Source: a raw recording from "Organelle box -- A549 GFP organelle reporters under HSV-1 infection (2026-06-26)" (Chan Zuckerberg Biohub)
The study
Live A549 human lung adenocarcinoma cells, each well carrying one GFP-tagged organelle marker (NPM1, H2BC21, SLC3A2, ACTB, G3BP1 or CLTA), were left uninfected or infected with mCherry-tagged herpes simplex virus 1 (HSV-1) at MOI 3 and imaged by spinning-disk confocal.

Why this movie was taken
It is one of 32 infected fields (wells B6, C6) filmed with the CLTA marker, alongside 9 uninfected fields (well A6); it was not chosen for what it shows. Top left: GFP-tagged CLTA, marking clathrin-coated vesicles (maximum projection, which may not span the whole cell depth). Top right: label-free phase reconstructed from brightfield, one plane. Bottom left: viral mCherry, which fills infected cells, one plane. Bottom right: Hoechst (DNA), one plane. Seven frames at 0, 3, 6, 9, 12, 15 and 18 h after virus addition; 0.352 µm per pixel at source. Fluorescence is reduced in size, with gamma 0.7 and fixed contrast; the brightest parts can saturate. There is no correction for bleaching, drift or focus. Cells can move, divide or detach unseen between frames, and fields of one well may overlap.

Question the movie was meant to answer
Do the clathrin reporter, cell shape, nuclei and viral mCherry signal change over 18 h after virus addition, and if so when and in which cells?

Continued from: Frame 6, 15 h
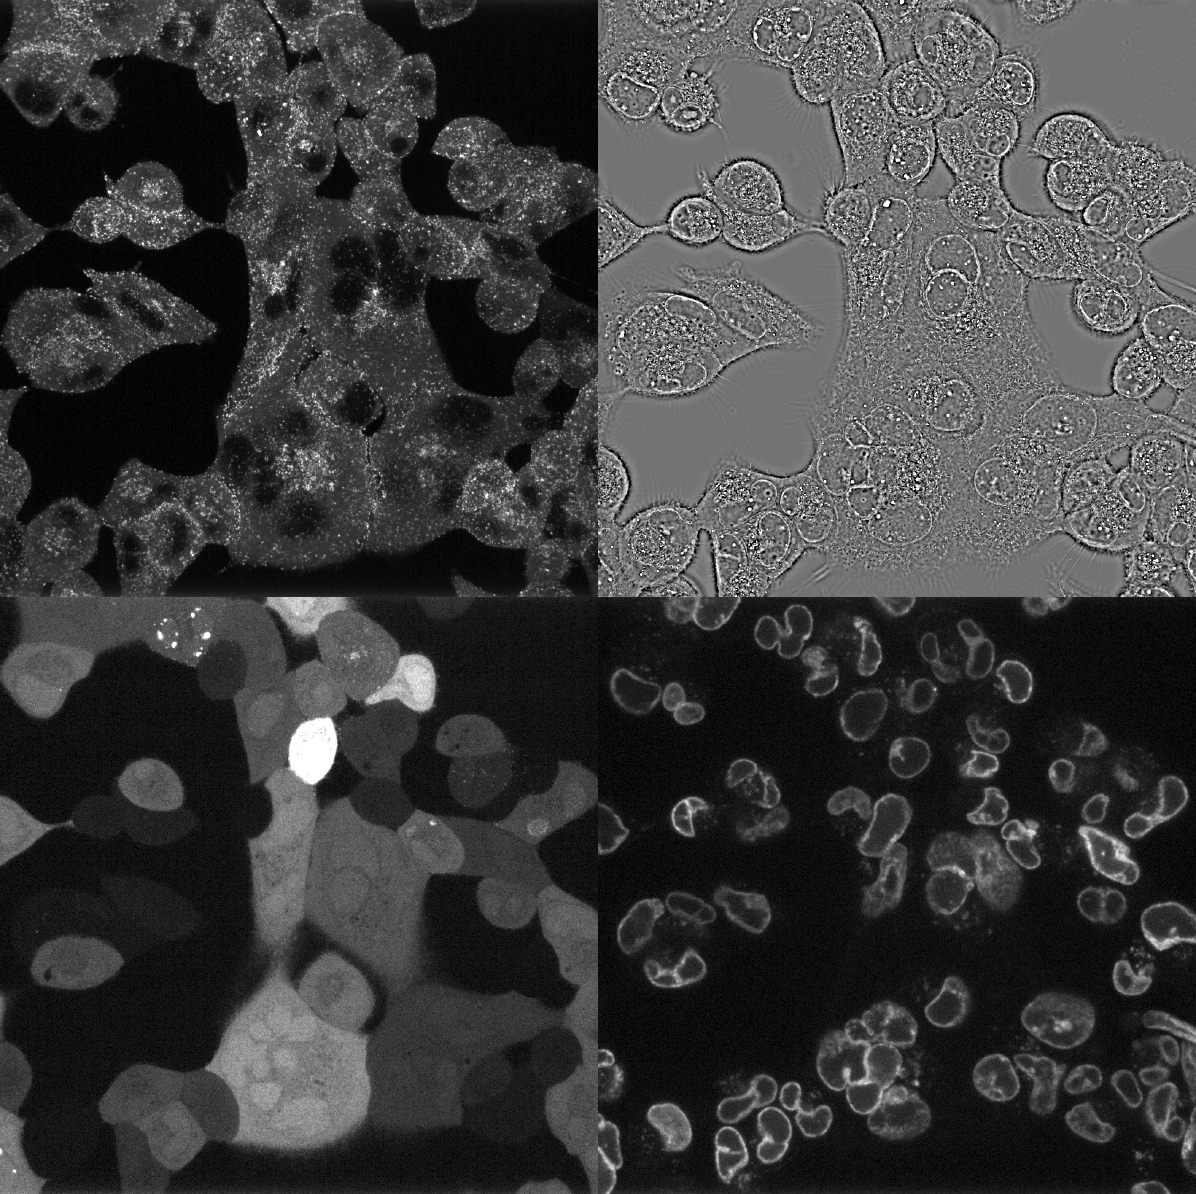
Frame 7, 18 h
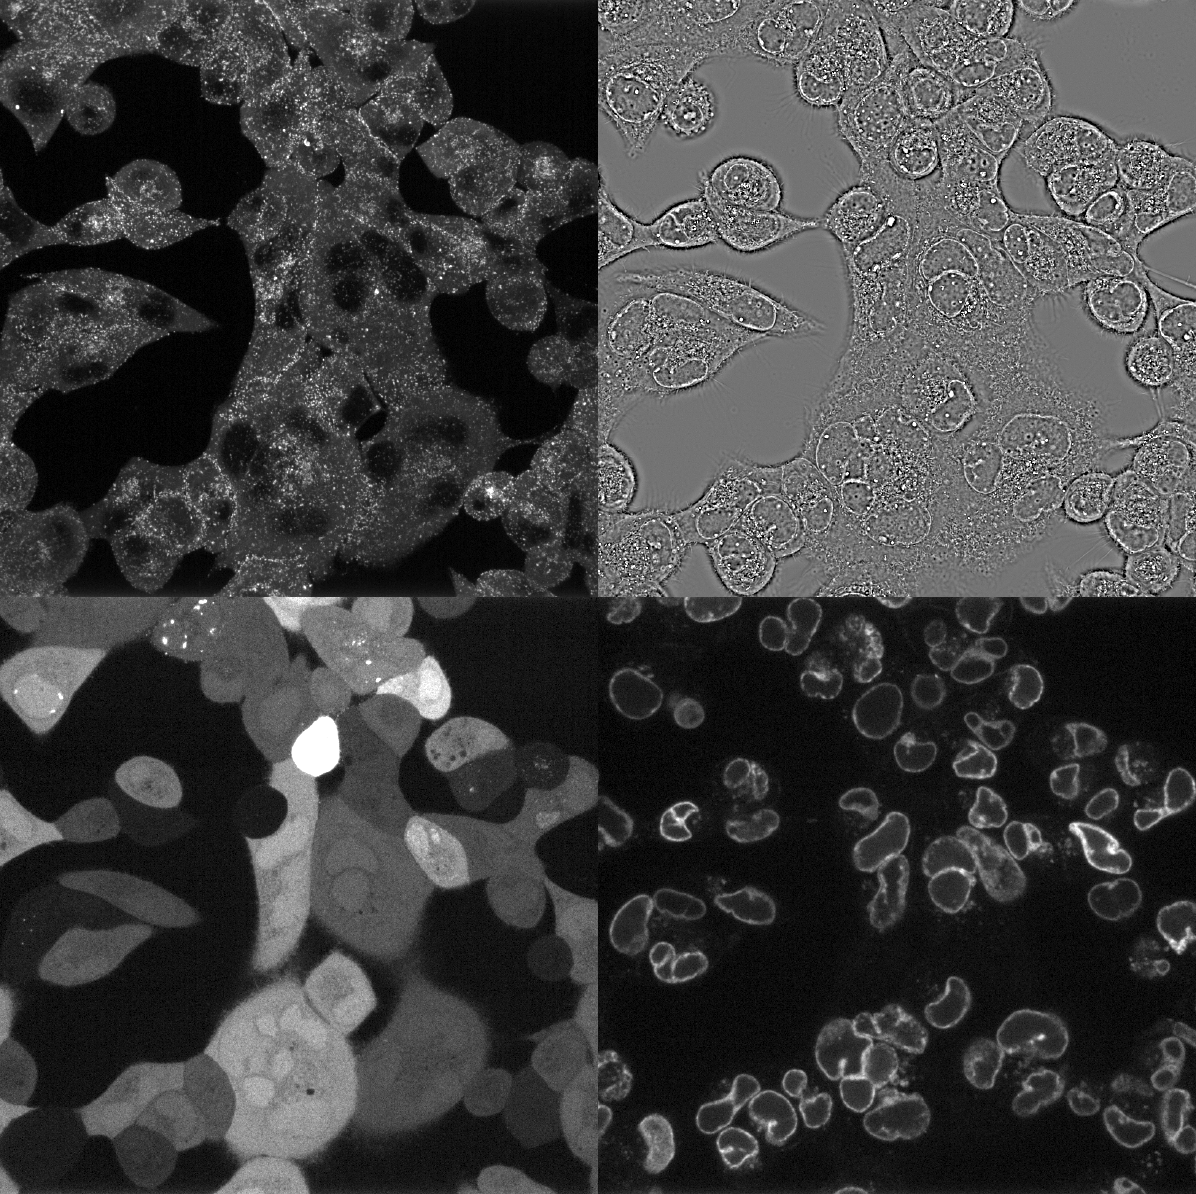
Infection advances to late-stage nuclear remodelling without obvious lysis, while most borders still hold. Late expressers catch up: in the isolated island, the faint spread part is now a distinct, brighter spindle cell beside a still-faint neighbour, so these cells have not mixed cytoplasm. A rounded cell pressed against the elongated strip remains almost mCherry-negative.

The large nucleus in the dim multinucleate cell changes from grainy and evenly filled to a thin Hoechst rim around a dark interior, as expected if replication compartments displaced host chromatin. mCherry is also enriched in more nuclei.

The lower multinucleate cell rounds further, its dim neighbour draws in, and the strip withdraws from it. The nestled cell still stays separate. In an upper cell, new mCherry puncta line the nuclear edge; they could be viral assemblies or reporter aggregates. Another cell has more dark vacuole-like spaces.

CLTA puncta persist, but clusters in the large multinucleate cells look less compact, perhaps from Golgi or endosome scattering or a changed projection depth.

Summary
HSV-1 delivers DNA to the nucleus, replicates there and redirects host cytoskeleton, adhesion and membrane traffic. At 0 h the A549 sheet was confluent, with scattered CLTA puncta, juxtanuclear clusters and grainy nuclei. It loosened barely by 3 h and then retracted: bare area reached about 11% at 6 h, 28% at 9 h and 32% at 12 h, then levelled off. Viral mCherry was first seen at 6 h in two clear and two barely detectable cells, in about ten areas by 9 h and in most cells by 12 h, and generally brightened to 18 h, though very unequally.

Thin chromatin rims around dim nuclear interiors appeared in a few nuclei at 6 h, about half at 12 h and nearly nine-tenths at 18 h, consistent with replication compartments displacing host DNA. Local fusion is likely: between 6 and 9 h separately bordered cells became evenly filled multinucleate ones, and at 15 h unequal areas equalised. Most borders nevertheless held. CLTA puncta persisted, and no widespread lysis was visible.

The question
Yes for mCherry, shape and nuclei; only weakly for clathrin. mCherry is absent at 0–3 h, detected at 6 h, in most cells by 12 h and stronger at 15–18 h. Shape changes mainly between 3 and 12 h, first in many cells below mCherry detection. Three uninfected fields, though sparser at the start (34–49% bare), closed to about 1% bare and kept evenly filled nuclei, with mitoses still visible at 12 and 18 h in some; two other infected fields retracted and gained rims like this one. Contraction and rims therefore go with infection. No mitosis is evident here after 0 h.

The early thinning of CLTA puncta also occurs without virus. Bright CLTA clusters occupy more of the cell area as cells contract, peaking at 12 h, then fall by about a fifth to a third by 18 h in all three infected fields but not in the uninfected ones. Rounding and projection depth could contribute. Three-hour gaps limit timing, and not every cell can be followed.

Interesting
1. Contraction precedes detectable mCherry (3–6 h). Early viral proteins may weaken adhesion, or the inoculum itself may act. The link to infection is well supported, the mechanism uncertain. Compare UV-inactivated virus and immediate-early mutants at matched density, imaging every 10 minutes.

2. Nuclear remodelling and mCherry are related but loosely. At 9 h, 6 of 8 positive nuclei but also about a fifth of negative ones had thin rims; in the isolated island at 18 h a very faint cell has one. Replication may proceed with little reporter, or a single optical plane may mislead. In other work, chromatin marginalisation tracks replication-compartment growth (PMC6832731), and reporter onset varies by over 3 h between cells (PMC5671993). Confidence is moderate. Label ICP8 or viral DNA and image full volumes.

3. Fusion is selective. A few cells appear to merge while touching neighbours keep sharply different mCherry levels (15–18 h). Cell fusion is described as rare in HSV-1 infection (PMC5962101), and some multinucleate or lobed-nucleus cells predate virus here. I am confident that most visible borders separate cytoplasms, and moderately confident of the 6–9 h and 12–15 h mergers. Mix differently labelled cells, track membranes from 0 h and test a gB-null virus.

4. CLTA clusters loosen after 12 h. Golgi fragmentation at very late stages is known from other HSV-1 imaging (PMC7948757), but no Golgi marker is present here. Confidence is low. Add a TGN marker and full-depth stacks.

